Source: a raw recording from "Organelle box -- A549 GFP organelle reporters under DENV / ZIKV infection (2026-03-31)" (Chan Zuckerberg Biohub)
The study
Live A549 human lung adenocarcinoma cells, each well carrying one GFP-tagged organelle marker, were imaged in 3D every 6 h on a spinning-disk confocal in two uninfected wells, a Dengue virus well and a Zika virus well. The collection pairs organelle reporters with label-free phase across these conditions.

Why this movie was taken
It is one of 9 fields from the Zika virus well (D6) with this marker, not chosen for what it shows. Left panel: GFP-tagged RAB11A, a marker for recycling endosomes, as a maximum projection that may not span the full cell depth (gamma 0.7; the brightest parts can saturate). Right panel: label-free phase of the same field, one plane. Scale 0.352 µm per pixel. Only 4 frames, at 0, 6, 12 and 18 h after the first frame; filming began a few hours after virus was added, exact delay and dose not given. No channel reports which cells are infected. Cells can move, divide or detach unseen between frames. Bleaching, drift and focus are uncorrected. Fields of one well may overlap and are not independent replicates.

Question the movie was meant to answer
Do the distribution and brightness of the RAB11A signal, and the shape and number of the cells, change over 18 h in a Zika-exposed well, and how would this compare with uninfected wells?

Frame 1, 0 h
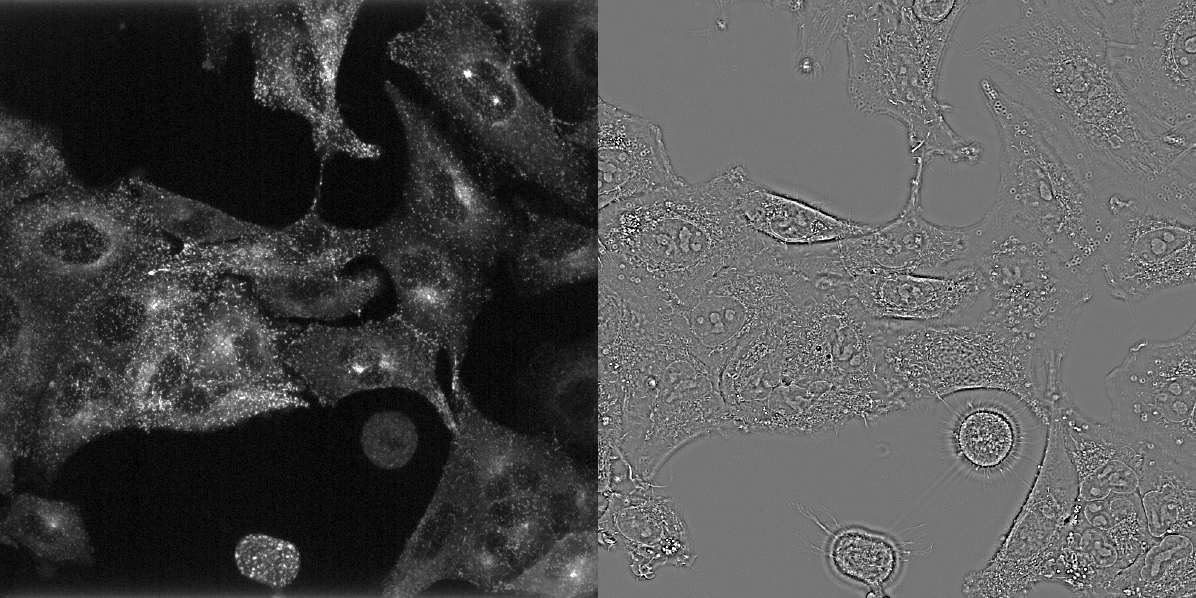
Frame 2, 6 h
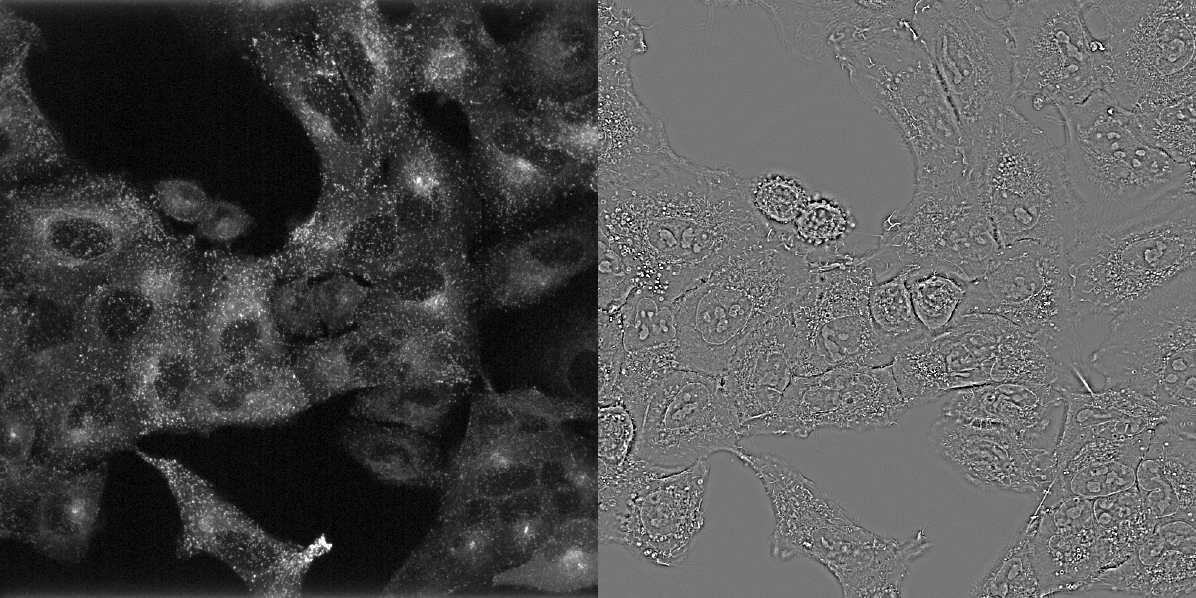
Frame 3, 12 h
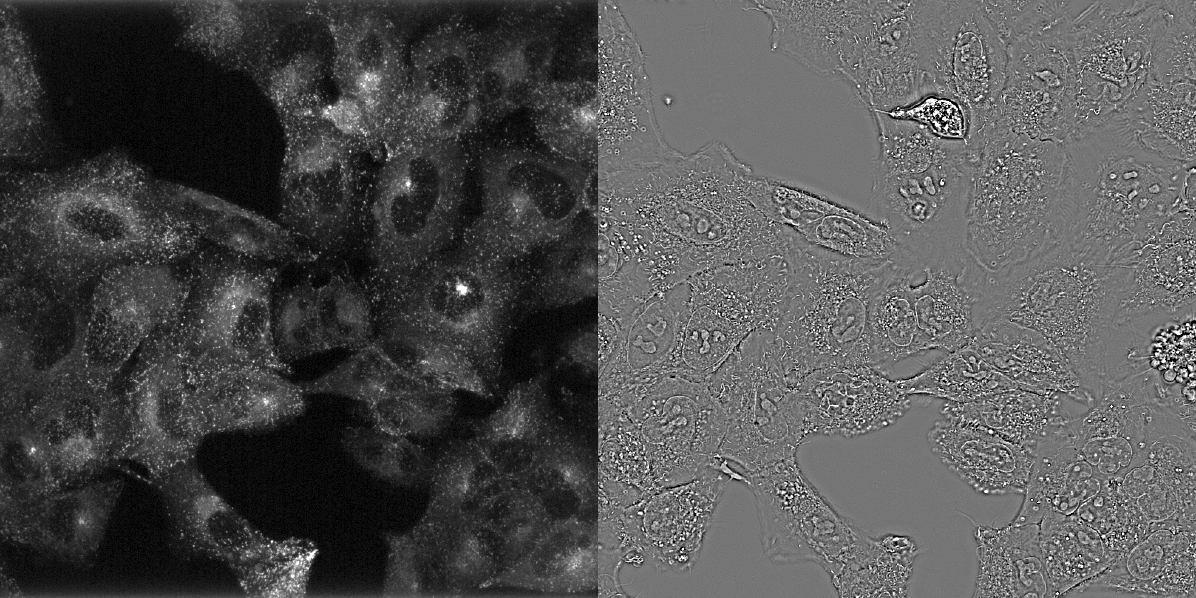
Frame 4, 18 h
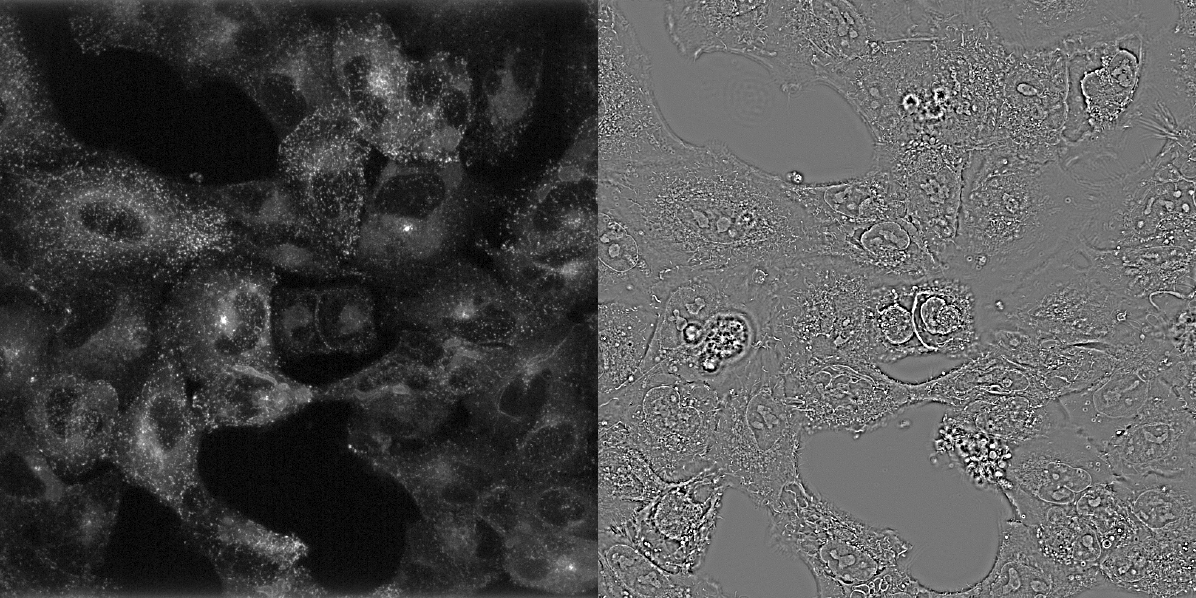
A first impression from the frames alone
A puncta-poor pair swaps peripheral RAB11A puncta for a continuous, refractile boundary. Seen: the single cell at 0 h and the pair at 6 to 18 h carry few RAB11A puncta compared with their neighbours. At 12 h a faint line divides the pair. By 18 h a smooth, curved RAB11A line outlines the boundary, and phase shows a thick refractile rim, while the square footprint barely changes. Inference: the sisters may be retracting from each other, one may be enclosing the other (entosis-like), a large vacuole may have formed, or an uncleaved or overlapping interface may be thickening. The inherited lack of puncta may reflect low reporter expression or RAB11A held in its soluble form. A continuous line could be real RAB11A on a limiting or plasma membrane, or a steep membrane seen edge-on in projection.

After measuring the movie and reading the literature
Paired cells gain a sharp shared wall
In one Zika-exposed field, one pair of dim touching cells gained a sharp shared wall by 18 h that also carried the recycling marker; whether the virus caused it is untested.

What cannot be settled comes first. There is one Zika well, no infection marker and no z-stack, and I did not run the wall test on dengue or uninfected contacts. A viral cause, and any special RAB11A recruitment, are therefore untested. The event itself is one pair.

A cell wedged in the sheet at 0 h is replaced by a touching pair at 6 h, most simply its daughters, although the division was not filmed. These cells are poor in bright RAB11A puncta throughout: 2.20 per 100 µm² against 5.27 around them at 0 h, 0.00 against 2.58 at 18 h. Their total signal is also only 0.56 to 0.79 of the surroundings, so low expression probably accounts for much of it. Dim puncta remain.

The boundary change is real. A broad rise at 12 h (1.33 times its flanks) becomes a narrow line at 18 h (2.24 times) along the whole trace. It lies on a thick phase wall; a mask from phase alone gives 1.76 against a null of 1.31. 'Swaps' is too strong, since puncta were few before the line appeared.

The line is an open arc, and each side keeps a nucleus and compact organelle mass, which favours two apposed cells over entosis or a vacuole. RAB11A contact lines also occur in uninfected and dengue cells, and active Rab11 gathers near fly junctions. The maximum projection brightens any vertical membrane and could produce the line's strength without recruitment; it would not produce the separate phase wall, but a single phase plane cannot tell a new wall from a change in cell height.

At 18 h, cells packed inside refractile rims or beside large clear chambers appear in 3 of 3 Zika fields and 0 of 3 dengue and uninfected fields, scored by eye and only partly blind. Phase-bright fraction agrees (56.7 to 93.8 per 10,000 against 10.2 to 26.2). Several measurements weaken this. ZIKV_1 was already high at 0 and 12 h. Long-rim counts put ZIKV_1 level with dengue at 18 h. Small vacuoles or chambers occur in one dengue and one uninfected field, and one ZIKV_6 cell had slits at 12 h. The three fields are one replicate.

I read the pair as a mild member of this late change (0.45), with an ordinary steep contact close behind (0.35). Vacuoles with Zika are already reported in neural progenitors (PMC9555206). What remains is a RAB11A line on one wall. A z-stack, membrane dye, viral stain and blind per-cell counts in several wells would decide.

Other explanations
1. Ordinary steep contact of sister cells, or height change, unrelated to virus (0.35). For: GFP contact lines exist in uninfected and dengue cells; projection brightens vertical walls; the pair was phase-contrasty at 6 h. Against: stronger rims cluster in Zika fields at 18 h. A stage-wide focus shift is disfavoured, as many neighbours look flat and sharp, but was not measured.
2. Large vacuole with RAB11A on its membrane (0.12). For: ZIKV_6 chamber septa 1.66 (null 1.06) and outer wall 2.66 (null 1.57), though overlap with neighbours was not excluded. Against: the line spans the pair between two nuclei.
3. Entosis-like enclosure (0.05). For: the right nucleus lies inside a curved wall; daughters can engulf each other. Against: the line is an open arc and both cells keep their places. Cannot be excluded without depth.
4. Low reporter expression explains the few puncta (about 0.7; compatible with all above). For: mean GFP 0.56-0.79 of the ring. Against: at 0 h bright puncta are 0.42 of the ring while mean is 0.79, a larger deficit, though a fixed threshold exaggerates it. RAB11A held soluble is untested.
5. Display or splice artefact (below 0.02): the line follows a wall in a separate channel under fixed contrast.

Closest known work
Nearest opened: PMC9555206 (passages). Zika-infected human neural progenitors form cytoplasmic vacuoles (217 of 247 virion-positive cells), linked to paraptosis-like death. Same: vacuolating change with Zika. Differs: another cell type, electron microscopy, no RAB11A in the passages read, no shared wall. Left as new: only a RAB11A line on one pair's wall, and that may be geometry.
PMC5612732 (opened, passages): activated Rab11 gathers at or near adherens junctions in fly epithelium, so RAB11 at contacts is expected. Differs: constitutively active mutant in fly; wild-type was grainy and apical.
PMC10754076 (opened, passages): Zika gathers ER into perinuclear replication compartments; resembles the compact masses, not the wall.
PMC5505699 (opened, passages): mitosis-driven entosis, including daughters engulfing each other; here no closed cell-in-cell is seen.
PMC5470047 (Monel 2017; not in the open collection): known only from its title, cited in PMC9555206, on massive vacuolization and paraptosis-like death with Zika.
PMC8091128 (abstract only): Rac1-PAK1 control of Rab11 at junctions.

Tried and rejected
An oriented line filter on GFP over six movies gave similar counts everywhere; its top hits were mostly protrusions, cell edges and fibres, so it neither isolates the target nor shows Zika enrichment. The bright-rim length count was confounded by rounded cells and open edges. Shuffled, rotated phase views of 12 and 18 h were scored by eye once, partly blind because I had seen most fields before (key); 0 and 6 h were not scored that way. Searches for Zika with RAB11A, and RAB11 on Zika vacuoles, returned no match. On the re-check I withdrew 'exceeds every tile' as decisive and 'none at 12 h', and lowered the virus-linked reading from 0.6 to 0.45.

